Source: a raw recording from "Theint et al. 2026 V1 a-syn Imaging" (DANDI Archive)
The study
Lewy body dementias involve alpha-synuclein aggregates in cortical neurons and impaired visual perception. The authors inject primary visual cortex (V1) of Thy1-jRGECO1a mice with alpha-synuclein pre-formed fibrils, which seed aggregates, or a control solution, then image the awake mice through a cranial window over the following months.

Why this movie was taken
It is one of many recordings made to compare spontaneous and visually evoked activity. It shows upper-layer V1 of awake, head-fixed mouse 866, 5 months after injection; fibril or control is not stated. Two-photon imaging of jRGECO1a, which brightens when neurons and their processes fire; it does not report aggregates. Left: fluorescence, fixed contrast. Right: dF/F above each pixel's 30th percentile, 0% (black) to +60% (white); faint flickering grain is photon noise. By protocol, gratings in one of 8 directions were shown to the opposite eye for 1 s, with 3 s of gray between; onsets and directions are unknown. The clip is an excerpt (raw frames 262-861 of 1500, 10 Hz), 4 raw frames averaged per frame: 150 frames, 0.4 s apart, 0 to 59.6 s. Pixels are 1.1 µm. Frames were rigidly aligned and smoothed; depth motion and bleaching were not corrected. It was not chosen for its content and may be uneventful.

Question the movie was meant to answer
What activity, if any, do V1 neurons and their processes show while the mouse views drifting gratings, and where and when?

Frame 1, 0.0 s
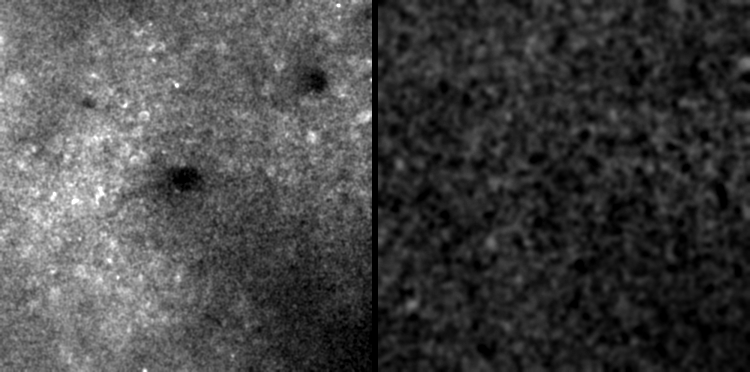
The tissue is upper-layer visual cortex, where excitatory neurons receive thalamic and local input and many fire preferentially to edges drifting in particular directions. Action potentials open voltage-gated calcium channels, and calcium binding brightens jRGECO1a within a fraction of a second. In Thy1-jRGECO1a mice the signal then halves in only 0.1-0.2 s (PMC6181368), so a brief burst should fill one or two frames, and anything lasting seconds implies continued spiking. Most of the baseline glow is neuropil, the dense mesh of dendrites and axons. Small rings about a cell body wide are probably somata whose nuclei exclude the indicator, while the compact bright specks may be processes or the lysosomal deposits known for jRGECO1a (PMC4846379). The dark round gaps are probably blood vessels crossing the plane, which contain no indicator.

The gratings test whether this network responds, and whether cells act singly or together. In the wider study, the question is whether seeded alpha-synuclein alters that activity, but this one animal of unstated treatment cannot answer it.

At this moment the network is near its resting level: dF/F is low throughout, with no bright soma, no traceable active dendrite and no field-wide neuropil rise. A few faint spots, such as one near the lower-left margin, could be weak local calcium signals or photon noise; persistence in later frames would distinguish them.

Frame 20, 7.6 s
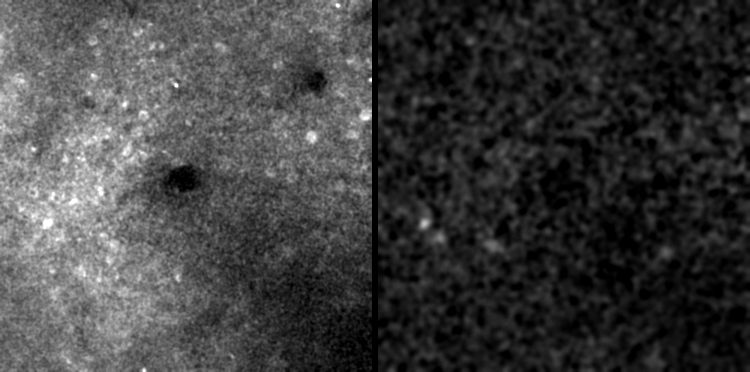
A few individual neurons or processes carry calcium signals while most of the local network stays quiet. A structure in the upper left tissue brightens from 2.0 s, is strongest at 2.8-3.6 s and fades by 4.0-4.4 s; with fast indicator decay, that length implies repeated spiking. Now, at 7.6 s, a soma-sized spot in the brighter tissue near the left edge stands out in both fluorescence and dF/F, as a short burst would make it. Weaker spots lie just beside it, a little farther toward the field centre and in the dim tissue to the right. Another spot, near the upper-right vessel, brightened only at 5.2 s.

The whole field also brightens at 2.4 and 6.4 s, 4 s apart like the grating cycle. At 6.4 s the rise is about as large inside the vessels, which hold no indicator, as in the tissue, so it is probably stray light from the screen and not calcium. At 2.4 s the bright tissue gains about twice as much as the vessels, after a gradual lift from 1.6 s, so some grating-driven neuropil activity is plausible on top. Two events cannot establish a response. The spot near the lower-left margin at 0 s did not persist.

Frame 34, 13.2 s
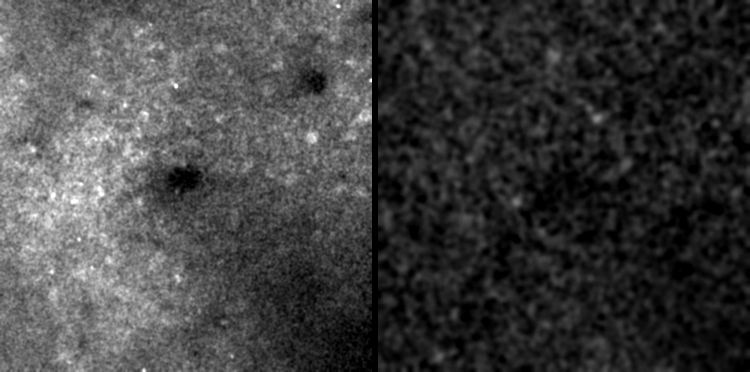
Two structures brighten and fade together here, so activity is sparse but not strictly one cell at a time. The spot toward the field centre and another in the dim tissue about 190 µm to its right are both faint at 7.6 s, strongest at 8.0 s, still bright at 8.4 s and nearly gone by 8.8 s; both reappear weakly at 9.6 s. They could be two neurons sharing input, or processes of one cell, but a single shared event may also be chance. The left-edge pair has returned to baseline by 8.4 s. Presence over several frames in fluorescence as well as dF/F makes noise unlikely, and the fast indicator means spiking probably continued through 8.4 s. Other spots appear alone at 9.2-9.6 s and 11.2 s.

At 10.4 s the whole field brightens diffusely without any standout soma. The increase is the same inside the vessels as in the brightest tissue, so it is probably stray screen light on the 4 s grating cycle (2.4, 6.4, 10.4 s) and not neuropil calcium. It marks the stimulus rhythm without showing a response.

Activity is minimal at 12.4 s. By 13.2 s, weak spots, two slightly elongated, appear between the vessels, possibly processes.

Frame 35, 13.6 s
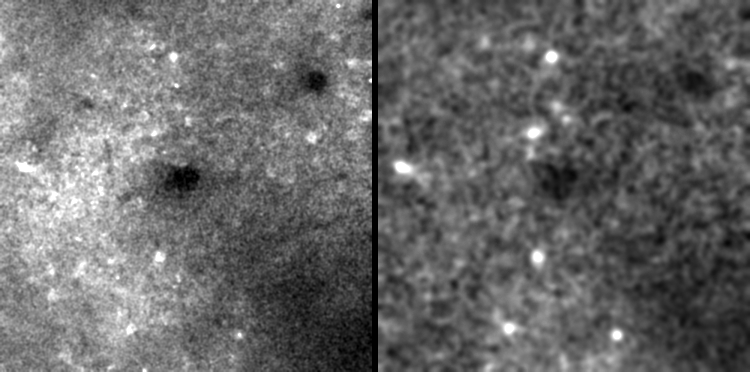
The cortex changes abruptly and together here: within 0.4 s at least six compact, roughly soma-sized spots reach the top of the dF/F range, scattered from the left edge to the lower field, and the neuropil brightens between them. The rise is proportional to tissue brightness while the vessels stay comparatively dark, so it is not stray screen light. Many neurons have probably fired near-synchronously while axons and dendrites carried widespread input, unlike the earlier sparse firing.

Depth motion is an alternative. Some small specks in the brighter left tissue lose contrast as the new spots appear, but the vessel keeps its size and the fixed pattern of the tissue is only slightly altered, so motion probably adds to the event and does not account for all of it. A movement by the awake mouse could do both, shifting the brain and raising the activity that fidgets are known to change in mouse V1 (PMC9512619).

The rise comes 3.2 s after the flash of 10.4 s, before the next 4 s step, so it is not timed like a grating response.

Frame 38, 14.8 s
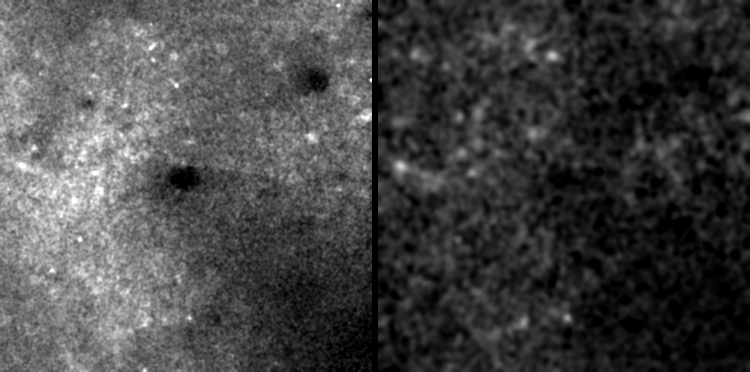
The group activation lasts about a second and then collapses toward rest. The neuropil stays high through 14.0 s, lifts slightly again at 14.4 s, on the 4 s step, and halves by 14.8 s. With an indicator that halves in 0.1-0.2 s in these mice (PMC6181368), so quick a fall is what the end of spiking should produce, and it does not by itself argue for movement.

The spots follow different courses, as separately firing structures would. The upper spot holds through 14.0 s and weakens over the next 0.8 s, while the left-edge spot keeps its contrast and has a faint elongated tail, perhaps a process. The spot just below the central vessel drops by nearly half at 14.0 s and is gone by 14.4 s. In the lower field, one spot is joined by a neighbour at 14.0 s, the neighbour dominates at 14.4 s, and by 14.8 s only weak spots remain; the clearest, farther right, has just appeared.

The fixed specks in the left tissue are slightly less well matched than usual until 14.8 s, so some depth motion may be mixed in. A synchronous activation, perhaps linked to a movement, remains the simpler reading.

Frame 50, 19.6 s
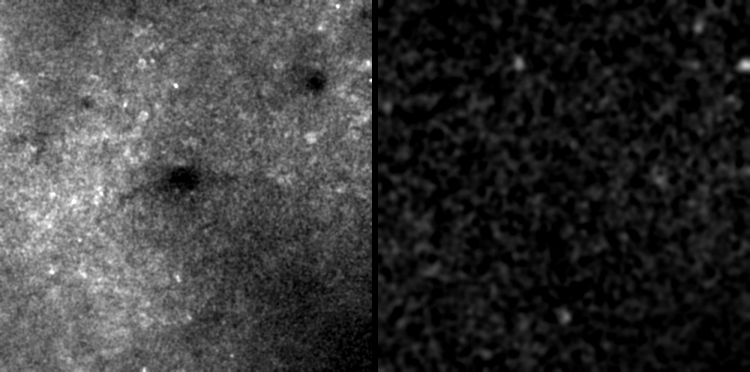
Neurons return to firing one or a few at a time, while the neuropil is interrupted by one field-wide response. A compact structure in the lower field, probably a small soma or a process in cross-section, brightens from 14.8 s, saturates dF/F at 15.6-16.8 s, then dims with a small rebound at 18.8 s and is still visible at 19.6 s. Calcium in these mice should halve in a fraction of a second, so about 5 s of signal means spiking that continued and gradually slowed. The vessels and fixed specks hold steady, so depth motion is unlikely.

Others follow in a staggered sequence: two spots to its left peak around 17.2 and 18.0 s, one near the right margin at 18.0 s, and a bright one in the left tissue at 18.8 s that is gone by 19.6 s. An upper spot peaks at 19.2 s, and another at the right edge is brightest at 19.6 s.

At 18.4 s, exactly on the 4 s step, the neuropil brightens strongly across the field. The bright tissue gains more than twice as much as the vessels, so this is more than stray screen light; the fixed pattern is unchanged, so motion is unlikely. It fits a grating-driven neuropil response, which gratings evoke reliably in other work (PMC5519560).

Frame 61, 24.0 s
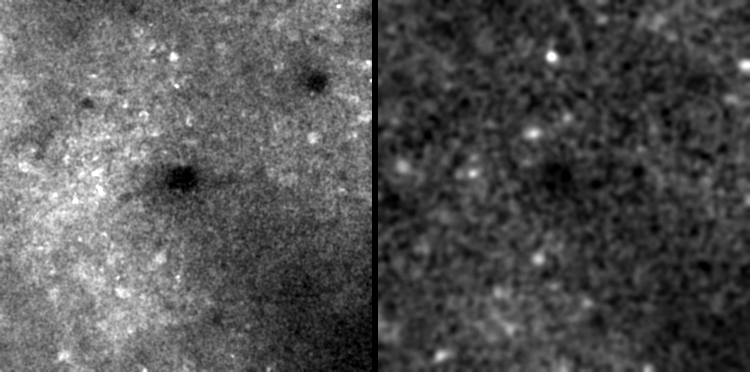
Cortical neurons and neuropil brighten together at 24.0 s after several quiet seconds. The lower-field structure is nearly dark by 20.4 s and weakly active again at 20.8-21.6 s, the right-edge spot fades by then, and only weak signals follow, including one low in the left tissue at 21.2-21.6 s. Between 23.2 and 24.0 s the neuropil rises across the field, and about eight compact spots, probably somata or processes, stand out. The right-edge one seems to be the same structure active at 19.6 s.

The upper spot, the one just above the central vessel, the left-edge one and the one below the vessel also lit at 13.6 s, so much the same group is active again. Coincident spiking plus widespread synaptic input fits well: the rise is stronger in bright tissue than in the vessels, and the vessel outlines and most fixed specks hold. Repeated movement to the same depth could also reveal the same structures, so motion may contribute.

The small field-wide rise at 22.4 s, on the 4 s step, is nearly equal in vessels and tissue, so it is probably stray screen light marking a grating. The group event begins about 1.2 s later, so spontaneous or arousal-linked activity is as plausible as a late grating response.

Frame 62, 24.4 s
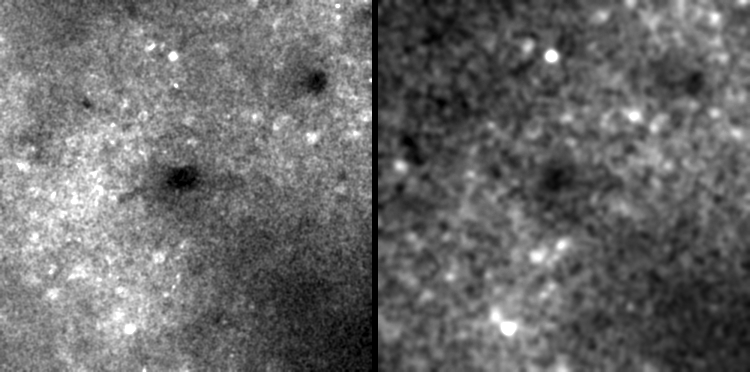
The cortex-wide brightening grows sharply over 0.4 s, most clearly in the neuropil between and around the two vessels and in the lower-left tissue, while the dim lower-right corner changes least. Axons and dendrites filling with calcium under widespread input could produce this, and it peaks 2 s after the last 4 s step, off the grating rhythm. The upper spot stays very bright and the left-edge one persists, as continuing spiking would allow, while new compact spots join between the vessels and in the lower field, including a very bright one with a smaller neighbour.

The spot just above the central vessel, the right-edge one and one near the bottom weaken greatly in the same interval. Indicator decay in these mice is fast enough for that if their spiking stopped. However, the fixed pattern of the tissue now departs from its neighbours more than at any earlier time, so the plane has probably also shifted in depth, perhaps as the mouse moved. Neural activation and motion are probably mixed here.

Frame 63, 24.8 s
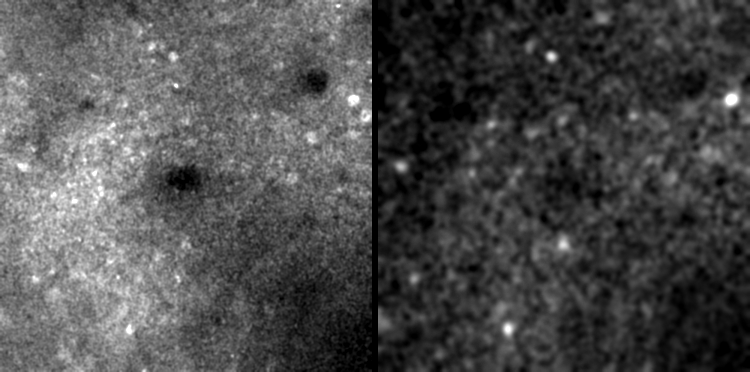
The network drops back toward rest, with field-wide dF/F halving in 0.4 s, a speed that calcium clearance in these mice allows once spiking ends. The spots between the vessels nearly vanish, as does the smaller neighbour of the bright lower-field spot. The left-edge, upper and lower-field spots stay bright, so some neurons or processes are probably still firing.

A different structure now joins them: near the right margin, about 40 µm below the right-edge spot of 24.0 s, a compact spot saturates dF/F. It was faint at 24.0 s and weaker at 24.4 s, so a fresh burst is likely. Its appearance late in the event shows that the group does not fire in one instant but over about a second.

The fixed pattern of the tissue is still disturbed, so depth motion probably continues to contribute and could have brought some of these structures into or out of focus.

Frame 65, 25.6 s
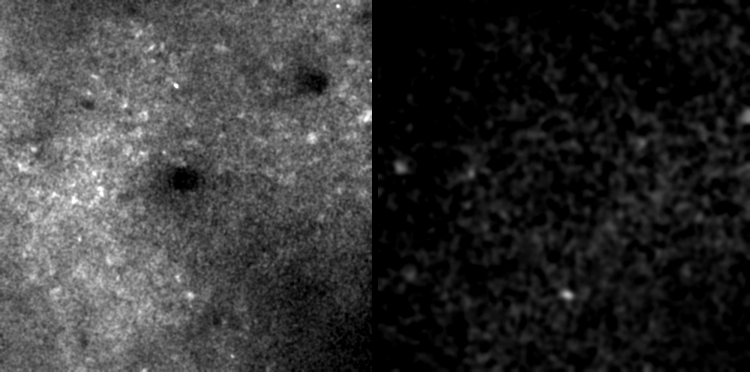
The network settles to a very quiet state: neuropil dF/F keeps falling at 25.2 s and by 25.6 s is near or below its reference level over most of the field, most completely in the upper left. The fixed pattern of the tissue has returned to normal by 25.2-25.6 s, so any shift of the focal plane is over.

The right-margin structure, saturated at 24.8 s, keeps about a third of its signal 0.4 s later, and the bright lower-field and upper spots also fade to faint traces. Indicator clearance in these mice is fast enough for this, so the group probably just stopped spiking. The left-edge structure dips at 25.2 s and partly recovers by 25.6 s, which suggests renewed firing.

A different compact structure in the lower field appears very bright at 25.2 s and dims by 25.6 s. With the plane steady, brief firing as the rest falls silent is the likelier explanation.

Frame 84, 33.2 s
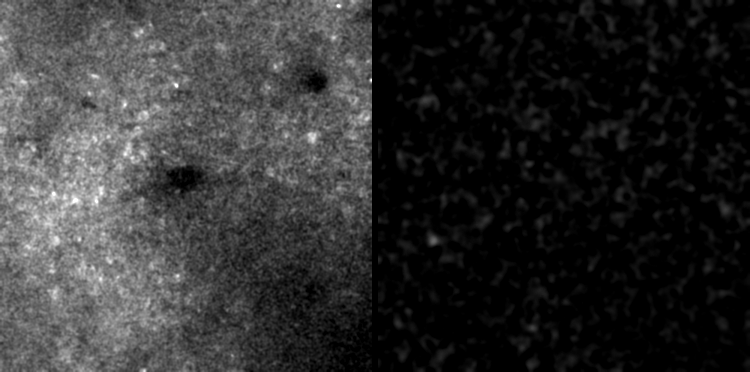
The local network falls almost silent, with one neuron or process still active at the start. The lower-field structure seen at 25.6 s dips at 26.0 s, brightens again to 26.8-27.2 s in the same place and is gone by 28.0 s, a course that fits two bouts of spiking while the plane is steady. The left-edge structure has faded by 26.8 s, when a weak pair appears in the left tissue.

A faint local neuropil patch low in the field at 28.0 s shrinks by 29.6 s, perhaps weak input to a few processes.

The field brightens briefly at 26.4 s and again at 30.4 s, both on the 4 s grating step. Each rise is about the same in vessels and tissue, so it is probably stray screen light: the stimulus continues on schedule, but these two gratings evoke no clear neuropil response above it. From 30.8 s the neuropil stays near reference. At 33.2 s a weak spot in the lower-left tissue could be new firing, if it persists.

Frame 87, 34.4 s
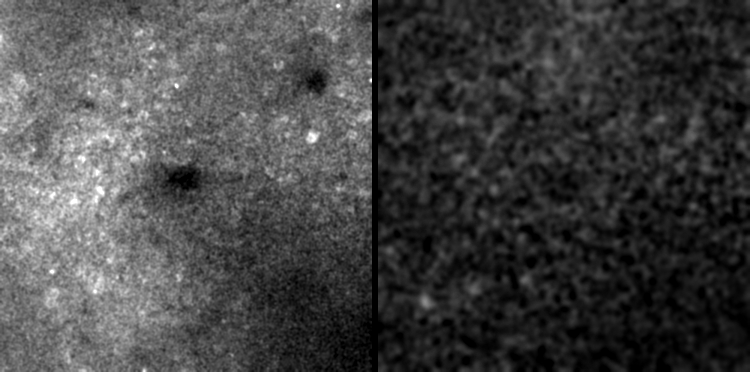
The neuropil brightens across the field at 34.4 s in what looks like a grating-driven response. dF/F is minimal at 33.6 s, lifts at 34.0 s and rises further at 34.4 s, most in the upper tissue, with no soma dominating. The time falls on the 4 s step counted from 2.4 s. Stray screen light adds a small equal step in vessels and tissue, but the bright tissue gains more than twice as much as the vessels, as calcium in axons and dendrites would. The tissue pattern is unchanged, so a focus shift is unlikely to explain it. The step at 30.4 s showed only the flat flash, so responses probably differ from grating to grating, perhaps with direction.

Before this, one compact structure near the right margin, probably a small soma or process, brightens at 33.6 s while the rest is silent, holds at 34.0 s and has lost its signal by 34.4 s, as a short bout of spiking should with this fast indicator. Weak spots then appear in the lower-left tissue. The earlier one there lasted only one frame, so it was not sustained firing.

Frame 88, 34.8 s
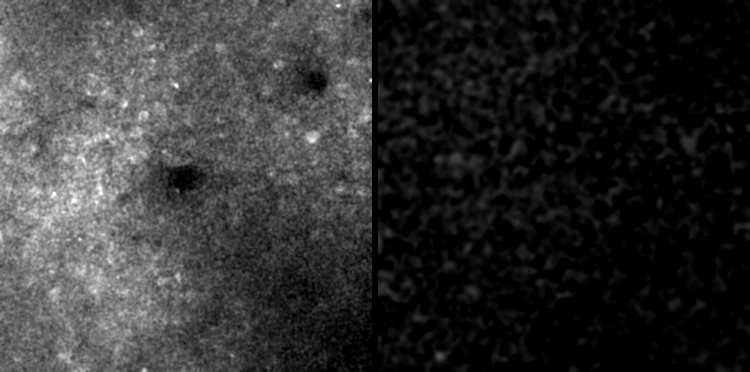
The neuropil response ends within 0.4 s. dF/F drops from modestly raised to near or below reference almost everywhere, most completely in the right half and lower right. jRGECO1a in these mice halves in 0.1-0.2 s (PMC6181368), so most of a brief neuropil signal should clear in one frame, and the stray screen light that accompanies each step switches off too. The fixed pattern of specks and rings matches neighbouring frames as well as usual at both 34.4 and 34.8 s, so a depth shift is not needed.

No neuron clearly fires: the weak lower-left spots of 34.4 s have largely gone, and only faint signals remain, including one near the bottom edge. A brisk neuropil rise with no bright soma suggests that the grating drove many axons and dendrites weakly, with little local spiking visible in this plane.

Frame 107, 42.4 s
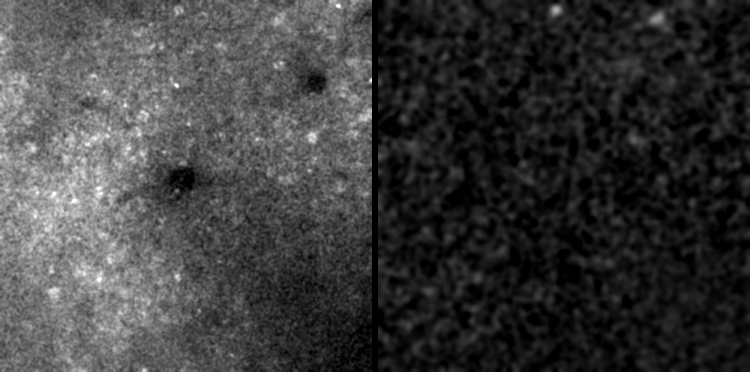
Sparse firing resumes against a very quiet network. One compact structure in the lower-left tissue, probably a small soma or process, stands out at 36.0 s, weakens, and is bright again at 36.8-37.2 s, with a fainter neighbour; both are nearly gone by 38.4 s. The strongest signal is a flash of the structure near the right margin at 39.6 s, in the same place as at 24.8 s, with the upper spot faintly beside it in time; it is largely gone by 40.0 s, as one short burst would be. A structure at the top edge is active from 41.2 to 42.0 s and one in the upper left tissue at 41.6-42.0 s.

The field brightens at 38.4 and 42.4 s, both on the 4 s step. At 38.4 s the rise is the same in vessels and tissue, so it is probably only stray screen light. At 42.4 s the tissue gains somewhat more, which leaves room for a weak neuropil response. The tissue pattern is unchanged, and scattered light inside the central vessel probably explains why its outline looks smaller. Two spots near the top edge appear at 42.4 s in different places from those at 41.2 s, probably staggered firing.

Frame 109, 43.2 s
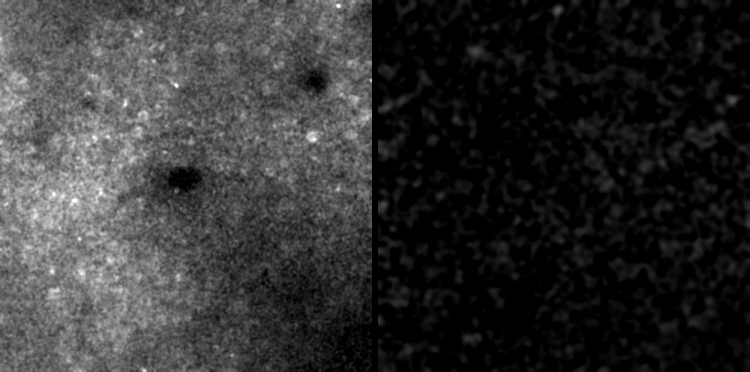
The field drops back to a very quiet state as the 42.4 s step ends. Nearly the whole fall in dF/F comes within 0.4 s, by 42.8 s, and little changes afterwards except a faint lift between and to the right of the vessels. Much of the 42.4 s rise was as large in the vessels as in the tissue, so the end of stray screen light explains most of the drop, and the fast clearance of jRGECO1a can explain the rest. The tissue pattern is the same before and after, so a change of focal plane is not needed.

One structure at the top edge, probably a small soma or process, truly fired: it dims in place over 0.8 s, long enough to imply that a little spiking continued, whereas its neighbour to the right is almost gone by 42.8 s. A weak spot near the right margin, where a structure flashed at 39.6 s, holds its place from 42.8 to 43.2 s and could be the start of new activity.

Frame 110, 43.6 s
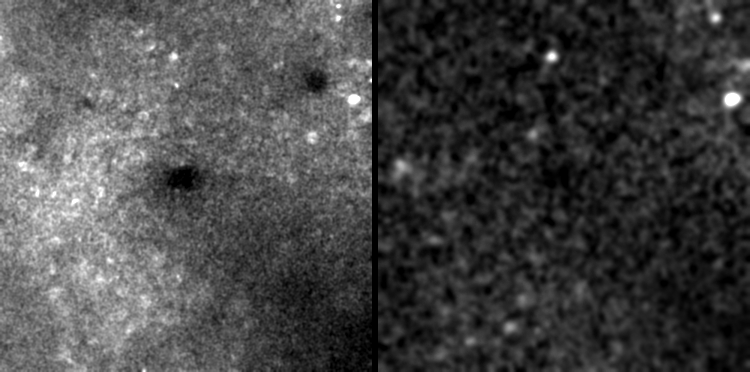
A group of neurons or processes lights up together as the quiet network brightens within 0.4 s. The strongest is the compact structure near the right margin, the weak spot of 42.8 and 43.2 s, which now saturates dF/F in the same place, as a burst of spikes adding calcium could do. The upper spot, the one just above the central vessel, the left-edge one and a lower-field one appear with it, and all four also lit in the events at 13.6 and 24.0 s. Others appear near the top and right edges and low in the field, while neuropil lifts modestly across the tissue and the vessels stay dark.

The return of the same set of spots suggests neurons that are repeatedly recruited together, perhaps when the mouse moves or is aroused. Movement to the same depth each time could also show the same structures, but the fixed pattern of the tissue is close to normal here, so motion is probably a minor part. The rise comes 1.2 s after the step at 42.4 s, so it is not timed like the grating responses. If the right-margin structure outlasts the others, continued spiking there is favoured.

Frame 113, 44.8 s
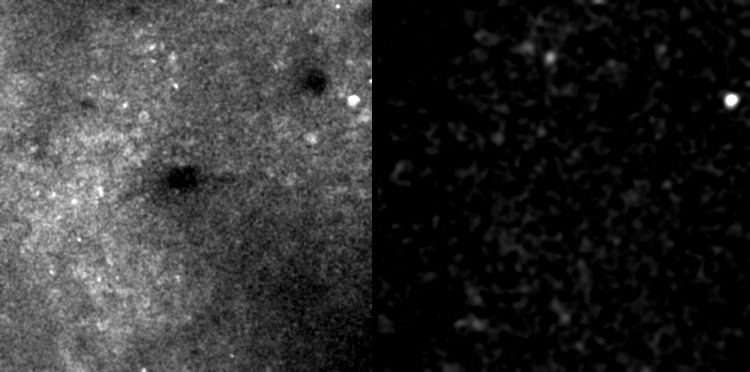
One neuron or process near the right margin stays strongly active while the rest of the network falls back to rest. Its dF/F is saturated in the same place from 43.6 to 44.8 s and outlasts the neuropil fall, so sustained or repeated spiking is clearly favoured over passage through focus. Saturation hides its true peak, but relative to the tissue around it the signal is still slightly growing at 44.8 s; its smaller footprint then reflects the fading neuropil around it, not clearance.

The upper spot also holds its place for 1.2 s and has dimmed by 44.8 s. The left-edge spot lasts until 44.4 s and has lost more than half its signal 0.4 s later, while a low left-tissue spot is faint at 44.0 s, brightest at 44.4 s and weak again at 44.8 s.

Neuropil stays raised at 44.0 s, most in the lower field, eases at 44.4 s and is back at rest by 44.8 s. A fall over 0.8 s suits calcium clearing as the group stops firing, although small changes in the tissue pattern at 44.0 and 44.8 s leave room for some depth motion.

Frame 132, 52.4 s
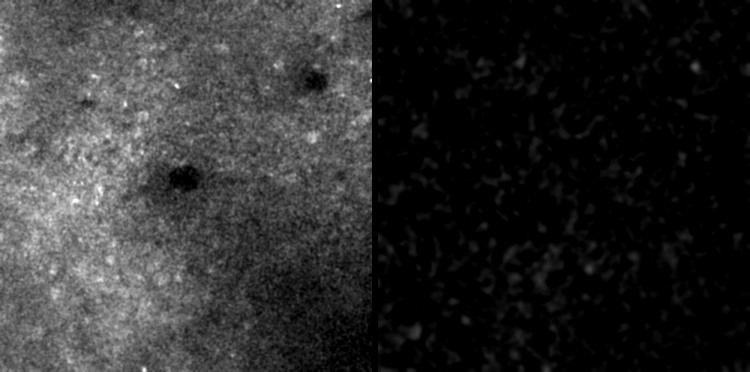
The neuron or process near the right margin keeps firing in bouts, while the rest of the network falls close to silence. Its signal dips by more than half at 45.6 s, returns to saturation at 46.0 s, stays strong to 47.2 s, sinks at 48.0 s, recovers partly at 48.8 s and is nearly gone by 50.0 s, always in the same place while the vessels hold steady. A single calcium load could only decline, so these rebounds show repeated spiking over about 7 s from 42.8 s.

Other neurons or processes fire briefly: one near the top right at 46.4-47.2 s and one at the top edge, very bright at 47.6 s, where a structure also fired at 42.4 s. Two spots between the vessels and one lower near the right margin appear at 48.8 s, and the right-edge structure is active again at 49.2-51.2 s.

The field brightens at 46.4 s, on the 4 s step, and the bright tissue gains more than the vessels, as a modest neuropil response on top of stray screen light would. At 50.4 s the step shows only a flat flash, equal in vessels and tissue, so this grating evokes no clear response. Neuropil is very low at 51.2-52.4 s.

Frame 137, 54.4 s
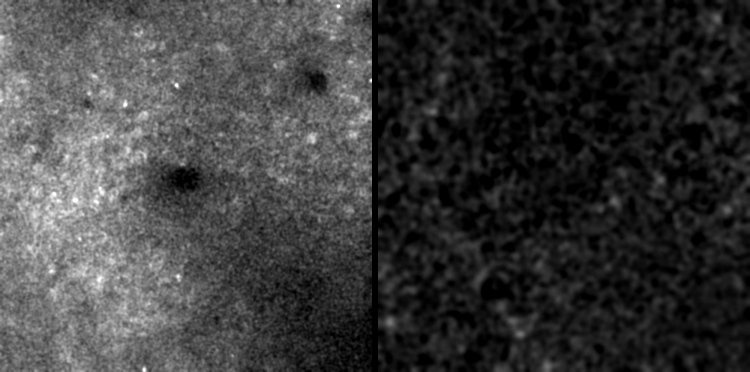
The neuropil climbs out of near silence at the next 4 s step, probably as a grating drives many axons and dendrites together. dF/F is almost nothing at 53.2 and 53.6 s, lifts at 54.0 s and is diffuse across the field at 54.4 s. Part of this is stray screen light, which also reaches the vessels, but the bright tissue gains more than twice as much as the central vessel. No soma dominates: only weak compact spots stand out at 54.4 s, between the vessels and low in the field, and they have not yet shown persistence. The tissue pattern is close to normal, so depth motion is a weaker explanation. Low in the lower-left tissue, a dark disc larger than the ring-like somata stays out of the rise; it matches no clear gap in fluorescence, so its cause is uncertain.

Not every step brings such a response: the one at 50.4 s was flat, while those at 18.4 and 34.4 s were similar to this, so the network may prefer some directions.

Before this, one small structure in the lower-left tissue, perhaps weakly firing, holds its place from 53.2 to 53.6 s, then disappears.

